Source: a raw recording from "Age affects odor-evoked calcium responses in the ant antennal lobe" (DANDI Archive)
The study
The authors image calcium in the antennal lobe of living clonal raider ants (Ooceraea biroi) given five general odorants, two alarm pheromones or paraffin oil solvent, at 3% or 48%. They ask whether odour coding differs between young, nurse-like ants (about two weeks) and older, forager-like ants (about two months).

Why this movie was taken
It is one recording of many, from the older, low-concentration group: a 61-day-old female worker given 3% 3-hexanone, a general odorant. It was not chosen for what it shows and may be uneventful. GCaMP6s (brighter when calcium rises) is in Orco-positive olfactory sensory neurons, whose axons end in the glomeruli. Volumetric two-photon imaging, right antennal lobe; up is lateral, right anterior, though the picture may be rotated or mirrored. Top row: mean of 4 planes 25-70 µm deep; bottom row: mean of 4 planes 85-130 µm deep; glomeruli elsewhere are missed. Left: fluorescence, contrast set separately for each row. Right: dF/F against the first 3 volumes (dark grey no change, brighter a rise, black a fall). 40 volumes, 1.21 s apart, 0-47.18 s; odour triggered 2.4-7.4 s. Pixel 0.385 µm. Planes were aligned in x and y only; depth shifts can cause flicker or mottling, and bleaching slow dimming.

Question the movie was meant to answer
Does fluorescence in the antennal lobe change in relation to the odour, and if so where, when and for how long?

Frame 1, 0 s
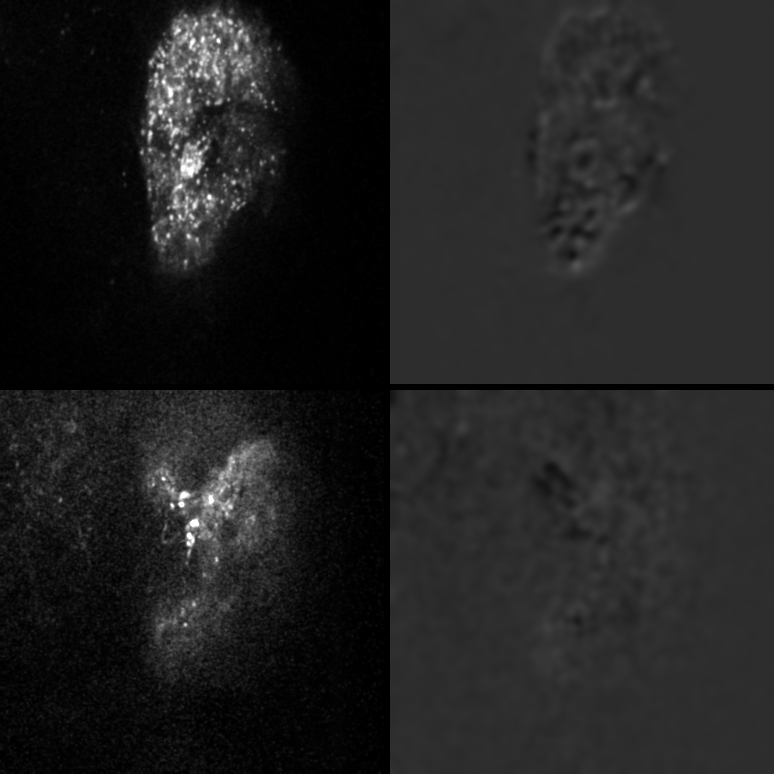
Olfactory sensory neurons in the ant's antenna send axons along the antennal nerve into the antennal lobe, where axons sharing a receptor generally converge on one glomerulus and synapse with projection neurons and local interneurons. Odorants open channels formed by a tuned receptor and its co-receptor Orco. The resulting spikes open voltage-gated calcium channels in the axon terminals, so GCaMP6s here reports sensory input to the lobe, not its output. In other ant work, each odour activates a limited set of the roughly 500 glomeruli; this trial asks whether 3% 3-hexanone does so in an old, forager-aged worker.

The lobe is now at rest, more than 2 s before the odour trigger. In the superficial planes, labelled axons fill an elongated neuropil with dense bright puncta, probably varicosities or terminals, although some may be reporter aggregates or autofluorescent granules. In the deeper planes, the signal narrows to a forked band with a few very bright spots at its junction, perhaps axon bundles running between glomerular groups; scattering dims this depth. No glomerulus stands out in dF/F. The paired light and dark mottling follows edges and puncta, which suggests slight tissue movement within the baseline rather than calcium change.

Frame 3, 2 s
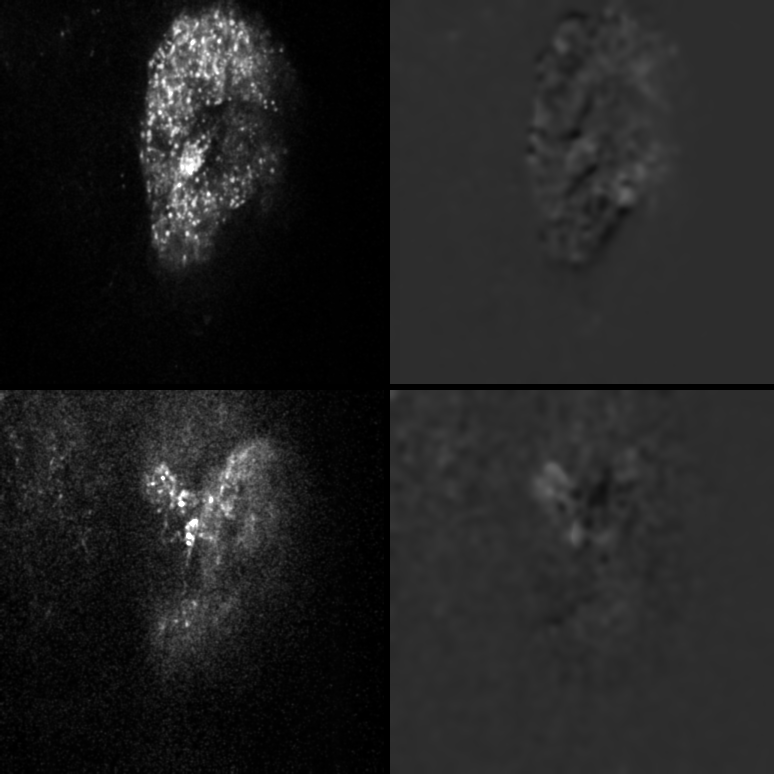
The sensory axons show no clear odour-driven calcium rise yet. This volume begins just as the odour is triggered, and vapour must still reach the antenna, open receptor channels and drive spikes before GCaMP6s can brighten.

In the deeper planes, one arm of the forked axon band and the base of the fork brighten, while a patch between the junction and the other arm dims slightly. The puncta themselves change, with more resolved in the first arm and some beside the junction weaker, so the brain has probably shifted in depth, perhaps with haemolymph pumping or muscle contraction. In the superficial planes, a bright patch beside a dark strip along the neuropil's margin fits the same movement. Spontaneous firing in the brighter arm cannot be excluded from one volume. Because this volume is part of the three-volume baseline, its brightening also helps explain why that arm looked dark at 0 s. A sensory response should persist in a glomerulus-sized patch without its puncta rearranging.

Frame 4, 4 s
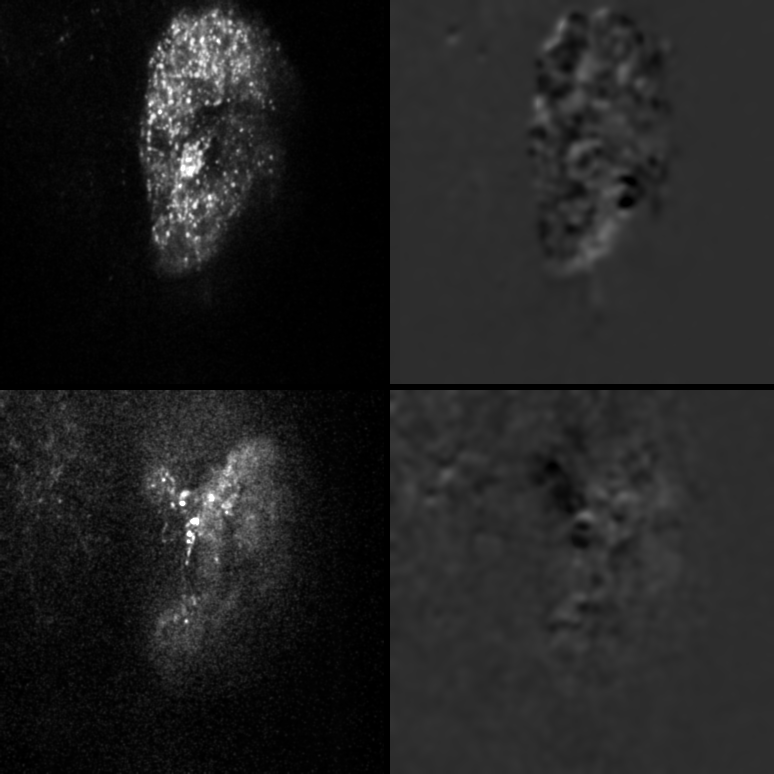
The sensory axons of one deep glomerulus have probably just begun to respond, in the volume that starts about 1.2 s after the trigger. A compact patch near the lobe's outer edge rises by roughly 12% while its surroundings change by only about 2%, and it is slightly brighter in raw fluorescence too. Vapour reaching the antenna and calcium entering terminals of one receptor class would give such a weak first rise, but one volume this close to the movement noise cannot prove it.

The lobe has also moved again. In the superficial planes, the marginal strip that was dark now brightens while the patch beside it turns dark, and fine light-dark mottling spreads over the whole neuropil. In the deeper planes, the arm that brightened at 2 s loses signal and resolved puncta. Such reversals at both depths suggest the brain slid along the imaging axis, which makes spontaneous firing in that arm less likely.

The ant may have moved in response to the odour or airflow, but one coincidence cannot show that. The bright superficial margin is a strip along the lobe's edge rather than a glomerulus, so it is poor evidence for input.

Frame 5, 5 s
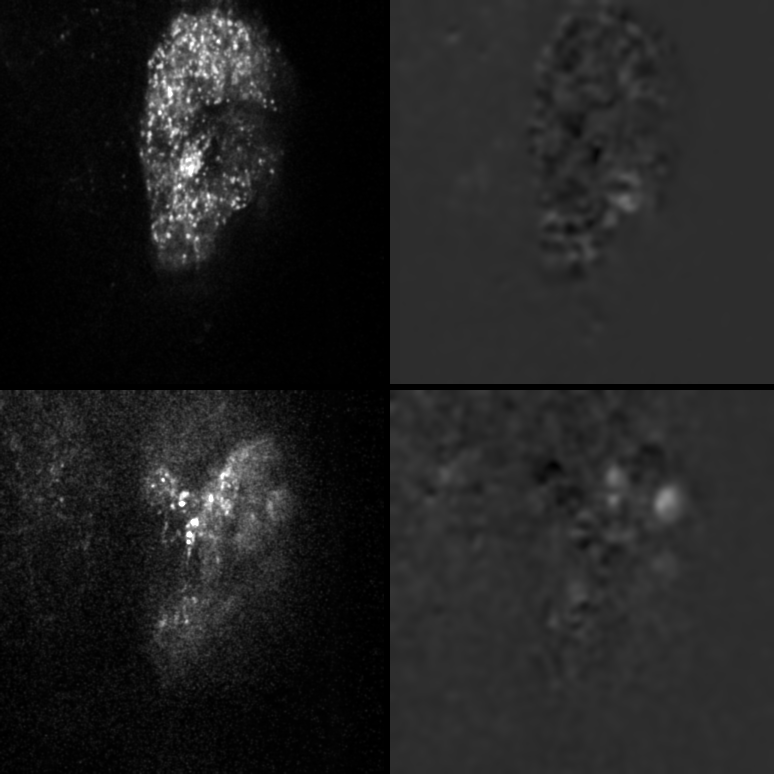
Sensory axons in what looks like one deep glomerulus are now clearly responding to 3-hexanone, about 2.4 s after the trigger and with the odour still on. In the deeper planes, a compact oval near the lobe's outer edge, on the side away from the bright puncta, stands out at about 40% in dF/F and is also visible in raw fluorescence. Calcium entering many terminals that share a receptor would fill such a patch. The faint rise seen at this spot at 4 s was therefore probably the start of the response. Unlike the movement-related changes, the oval is smooth and has no equally strong dark partner.

A fainter patch nearby could be weaker input. Two small spots along the inner, punctate edge of the fork arm nearest the oval are harder to separate from movement, because the brain has shifted again: in the superficial planes, the bright margin has faded and the dark patch beside it has turned bright. That weakens the case for odour input along that margin. Depth movement could still contribute to the oval, so persistence in later volumes is the test.

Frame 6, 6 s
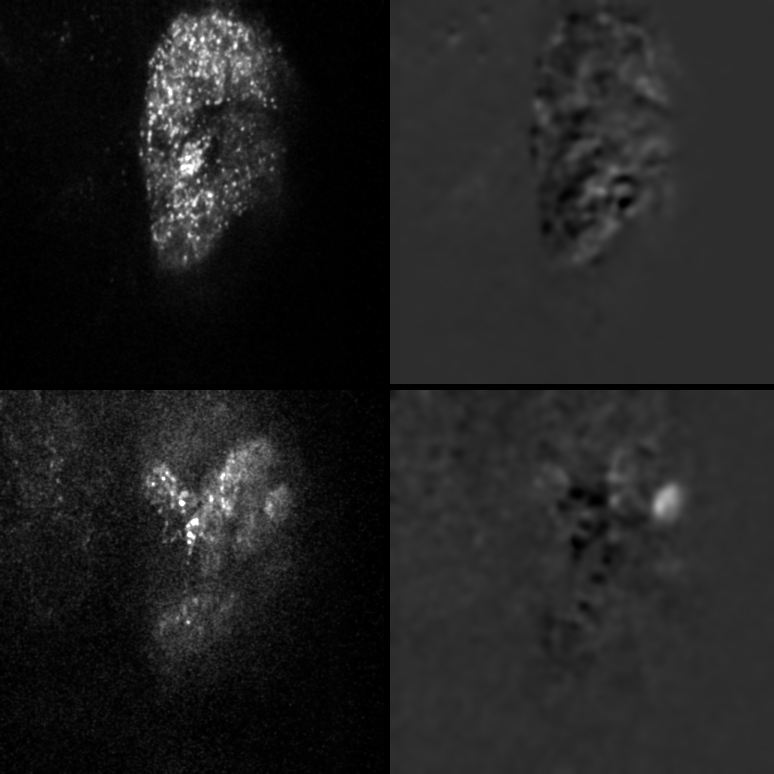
The sensory axons in the deep oval keep responding to 3-hexanone about 3.6 s after the trigger, with odour still being delivered. The patch holds its place and outline, climbs from about 40% to about 60% in dF/F, and is now sharper in raw fluorescence. This passes the first persistence test: the brain moved again, with puncta returning in both arms of the fork, yet the oval neither reversed nor broke up. Continued firing of one receptor class is the likeliest cause, with calcium entry outpacing clearance. Slow GCaMP6s kinetics would also make the signal build over successive volumes, although better focus may contribute to the brightening.

The fainter patch beside it looks paler but stays about as far above its own surroundings as at 5 s, so weak input to a second glomerulus remains possible. The two spots by the fork have joined into a thin outline beside dark patches, which favours displacement. In the superficial planes, the axons show only rearranged mottling and another bright marginal strip, with no comparable glomerular response.

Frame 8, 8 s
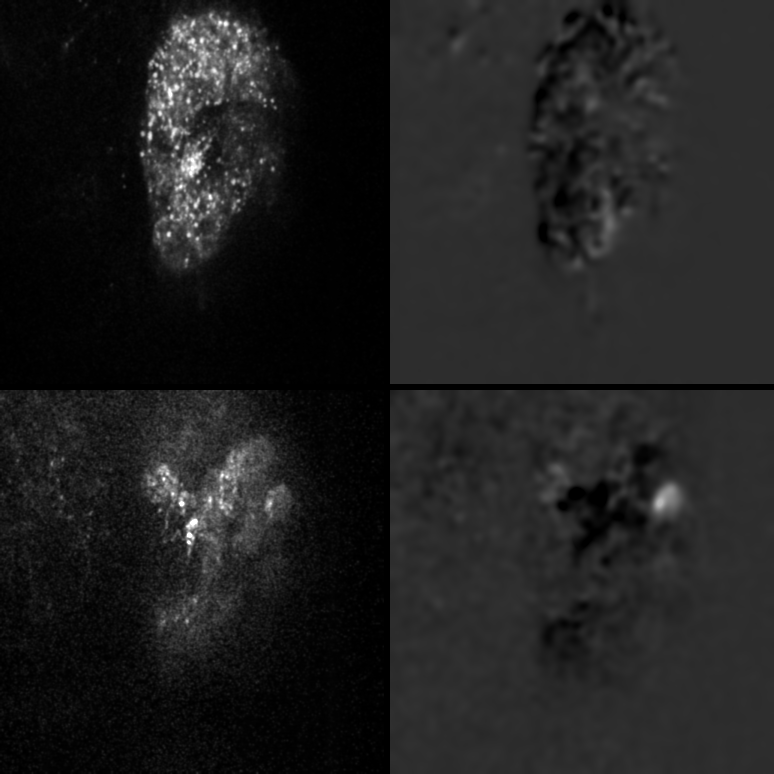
The sensory axons of the deep glomerulus reach their strongest calcium signal at about 7 s, at the end of the odour, and keep much of it at 8 s. The oval peaks near 80% in dF/F, then falls to about 55% a volume later, keeping its place while the brightest part narrows to one side. Part of that drop is probably another depth shift, because the axons around the fork and the patch farther along the neuropil also darken at 8 s. Adapting receptor firing or departing vapour could account for the rest, since the oval loses contrast with its own surroundings too. Residual vapour, continued firing, slow calcium clearance and slow GCaMP6s decay could all prolong what remains. That the oval stays bright amid this darkening strengthens the case for odour-evoked input.

The faint neighbouring patch is clearer at 7 s as a smooth, rounded area and much weaker at 8 s, but it dims along with the tissue around it and stays slightly brighter than that tissue. It may be a weakly activated glomerulus whose signal depth shifts partly hide. The superficial axons still show only changing mottling and edge strips, with no lasting glomerular rise.

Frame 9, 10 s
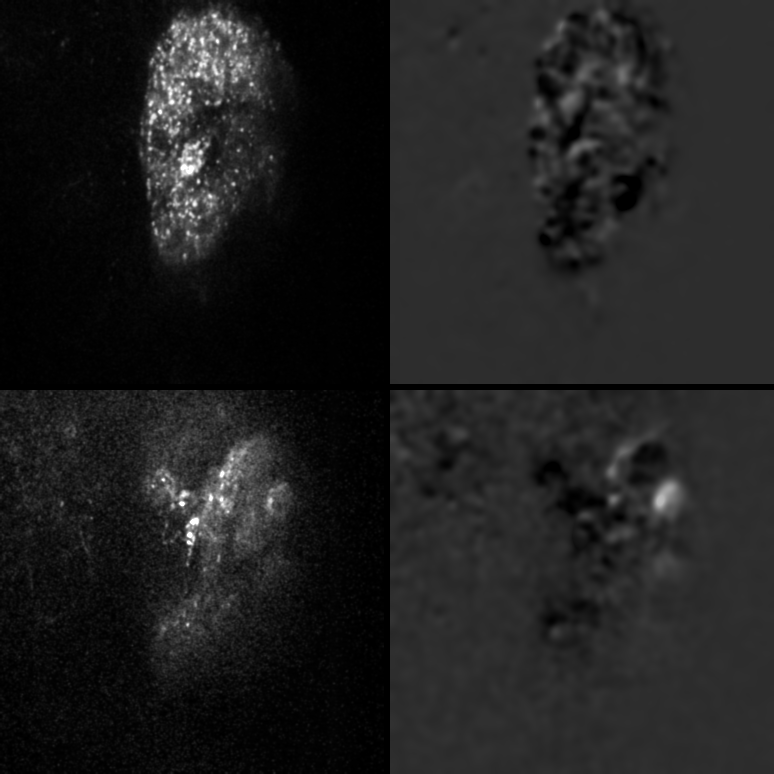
The sensory axons of the deep oval still hold raised calcium more than 2 s after the odour trigger ended. The oval is only slightly brighter than at 8 s, near 60% in dF/F, and has not regained its 7 s level, so movement explains part of that drop and the response has probably passed its peak. Lingering vapour with continued firing would sustain the signal, and slow GCaMP6s decay would extend it.

The faint neighbouring patch becomes clear again in the same place as the axons around the fork regain some of their lost signal. Its fixed position and its lasting excess over the tissue beside it support a weakly activated second glomerulus, dimmed at some brain depths, though depth change alone could still produce it.

A rounded dark area with a bright rim now appears at the end of the fork arm near the oval, and the superficial axons show a compact dark patch near their margin. Presynaptic inhibition could lower terminal calcium, but the paired rim and rearranged mottling favour displacement. No lasting rise appears superficially.

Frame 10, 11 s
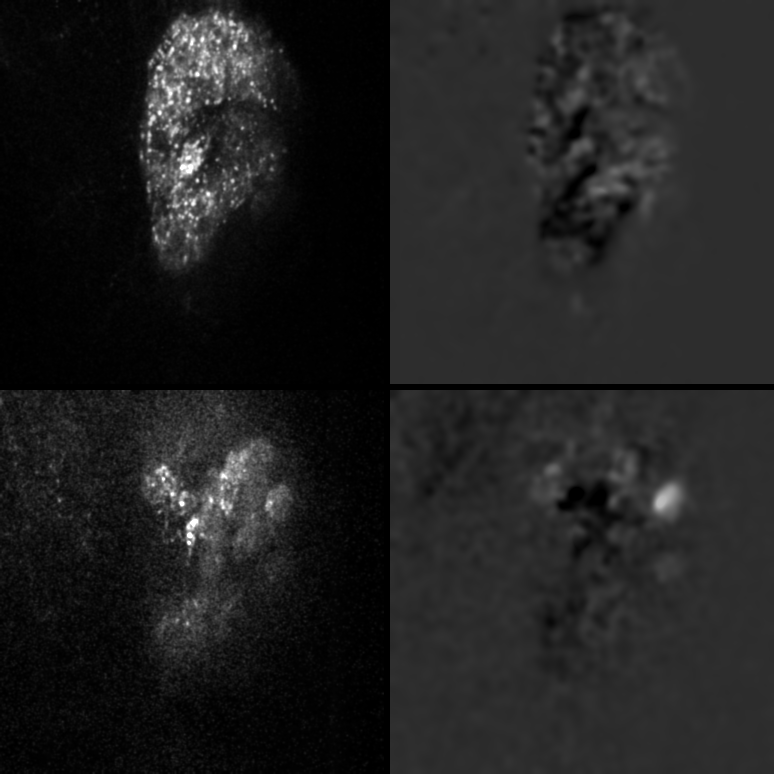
The sensory axons of the deep oval still hold raised calcium about 3.5 s after the odour trigger ended. The patch keeps its place and outline in both dF/F and raw fluorescence, and at about 65% it is slightly brighter than at 8 and 10 s though still below its 7 s peak. The response is therefore on a plateau, with no steady decline yet. Lingering vapour that keeps the receptors firing, or slow calcium clearance and slow GCaMP6s decay, could each hold it up.

The faint neighbour remains as a dimmer, smooth, rounded patch. Staying put while the tissue around it rearranges favours a second, weakly driven glomerulus.

The dark, bright-rimmed area at the end of the nearby fork arm has largely gone, while the other arm turns from dark to slightly bright and the junction darkens. Reversal within one volume supports displacement over presynaptic inhibition. The superficial dark patch likewise breaks into streaks, with no glomerular rise there.

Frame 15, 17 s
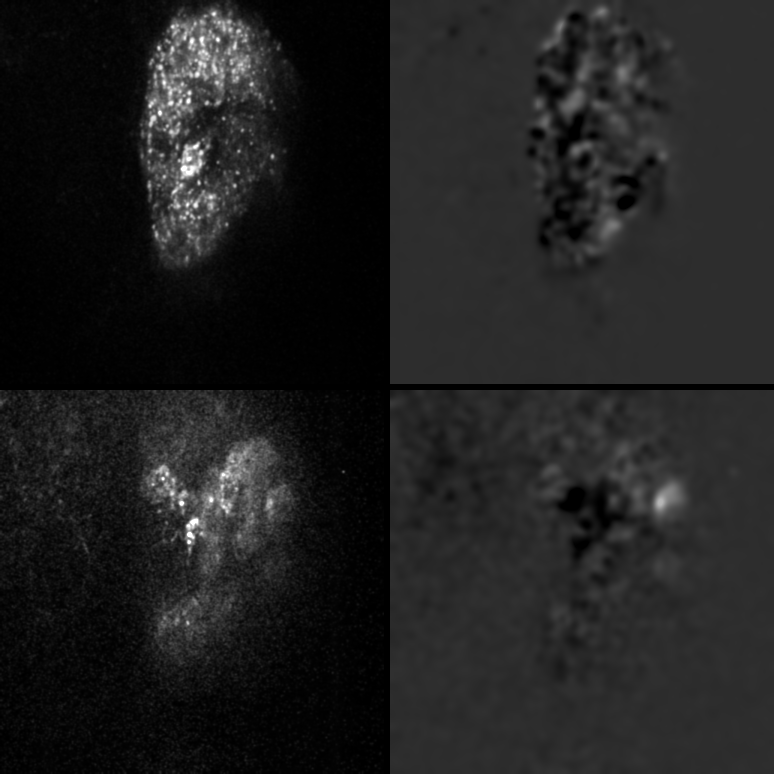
The sensory axons of the deep oval have probably begun to recover, though they still hold strongly raised calcium almost 10 s after the odour trigger ended. The oval stays at about 60-65% in dF/F until 13 s, then steps down to about 50% at 15 s and remains there at 17 s. At 17 s its signal is uneven, brightest on the side facing the fork, which may reflect a small depth shift. Falling calcium is still the likelier cause of the decline, because the patch keeps its place and stays dimmer over several volumes. In other neurons GCaMP6s usually decays within a few seconds, so sensor kinetics alone, which I offered earlier, explain this long tail poorly; lingering vapour, prolonged receptor firing or slow calcium clearance is probably also involved.

The faint neighbour is pale but has not gone: it stays brighter than the tissue beside it in every volume, about as much as at 5-6 s. Such persistence favours a weak, lasting response in a second glomerulus. In the superficial axons, a dark patch near the margin comes and goes amid shifting mottling, again favouring movement over inhibition.

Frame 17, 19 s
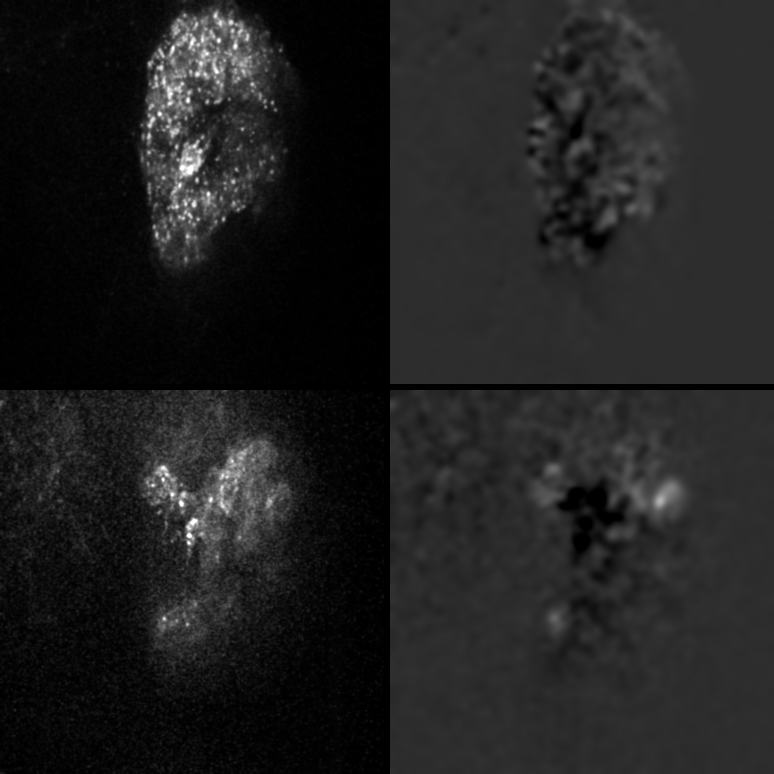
The sensory axons of the deep oval continue to recover slowly, their calcium still well above baseline nearly 12 s after the odour trigger ended. The oval is slightly dimmer than at 17 s in dF/F, at about 45%, and in raw fluorescence its outline softens while a bright spot on its inner side stays distinct; it keeps its place. Gradual calcium clearance as receptor firing wanes probably explains the decline, although movement makes its rate uncertain. The faint neighbour shows weakly at 18 s and is paler at 19 s, so it adds little new evidence.

A small spot in the deep axon group beyond the fork appears at 18 s and weakens at 19 s. Bright puncta come into view there at the same time, which favours a depth shift over a delayed odour response, though brief spontaneous firing remains possible. In the superficial axons, the dark marginal patch persists through 18 s, then gives way to mild brightening at 19 s while a new dark patch forms farther along the edge, again suggesting displacement rather than inhibition.

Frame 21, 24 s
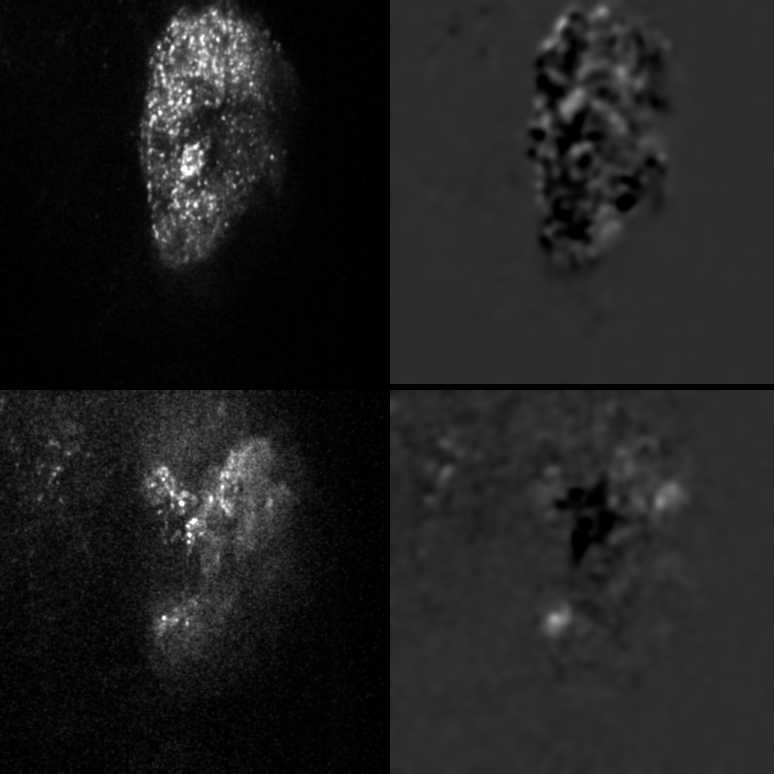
The sensory axons of the deep oval keep recovering, but almost 17 s after the odour trigger ended they still hold about half the calcium signal they had at 10-13 s. The oval dims gradually in dF/F, to about 32%, without moving, while the tissue around it changes from volume to volume. This fits slow calcium clearance as receptor firing wanes better than movement alone.

The spot in the deep axon group beyond the fork stays faint at 21 and 22 s, then brightens at 23 and 24 s. It holds a few bright puncta, and at 24 s puncta also appear in tissue well away from the fork, so a depth shift is still likely. Spontaneous firing is possible, but an odour response starting this late is improbable.

The superficial axons switch between two repeating patterns: 23 s resembles 19 s, while 21, 22 and 24 s share a dark marginal patch. The brain probably moves back and forth between two positions, perhaps with haemolymph pumping or muscle activity, so the patch is poor evidence for inhibition.

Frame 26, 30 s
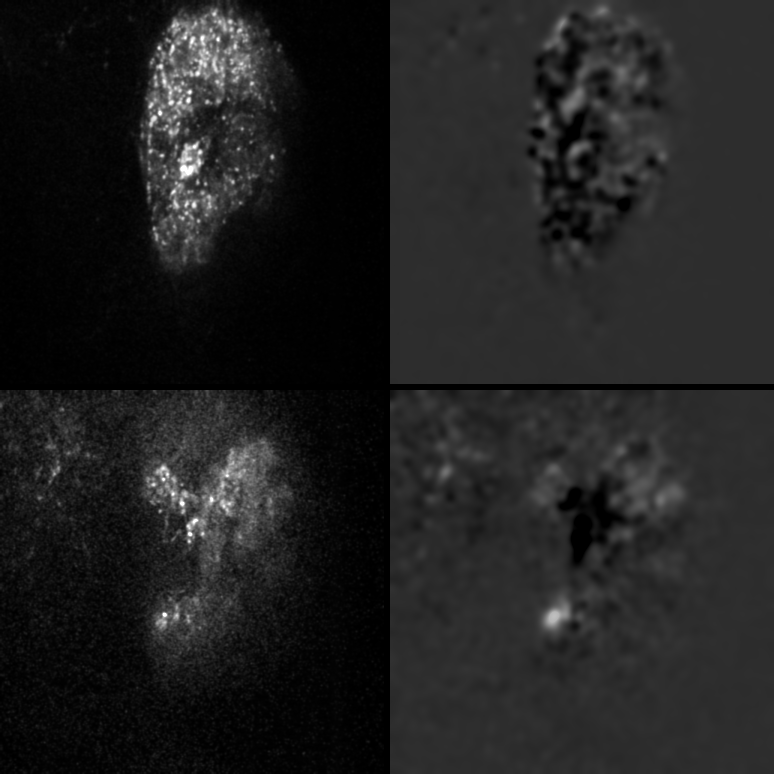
The sensory axons of the deep oval are still recovering about 23 s after the odour trigger ended. At 30 s the patch remains about 25% above baseline, a little over a third of its level at 10-13 s, while tissue around it is within about 5%. It stays in place and fades smoothly, although mild brightening of the nearby fork arm now softens its edge, so displacement may add a little.

The spot in the deep axon group beyond the fork lasts through every volume and is brightest at 30 s, but it dips at 28 s and rebounds. Its ups and downs partly follow the rest of the deep axons, and the distant puncta also weaken at 27-28 s and return at 29 s, so movement probably shapes it. A depth drift with to-and-fro steps, bringing its bright puncta into view, is likeliest, as a small dark partner lies beside it; sustained spontaneous firing is possible.

The superficial axons mostly keep the dark marginal patch, but 27 and 28 s each differ, so my two-position description was too simple. No glomerular response appears there.

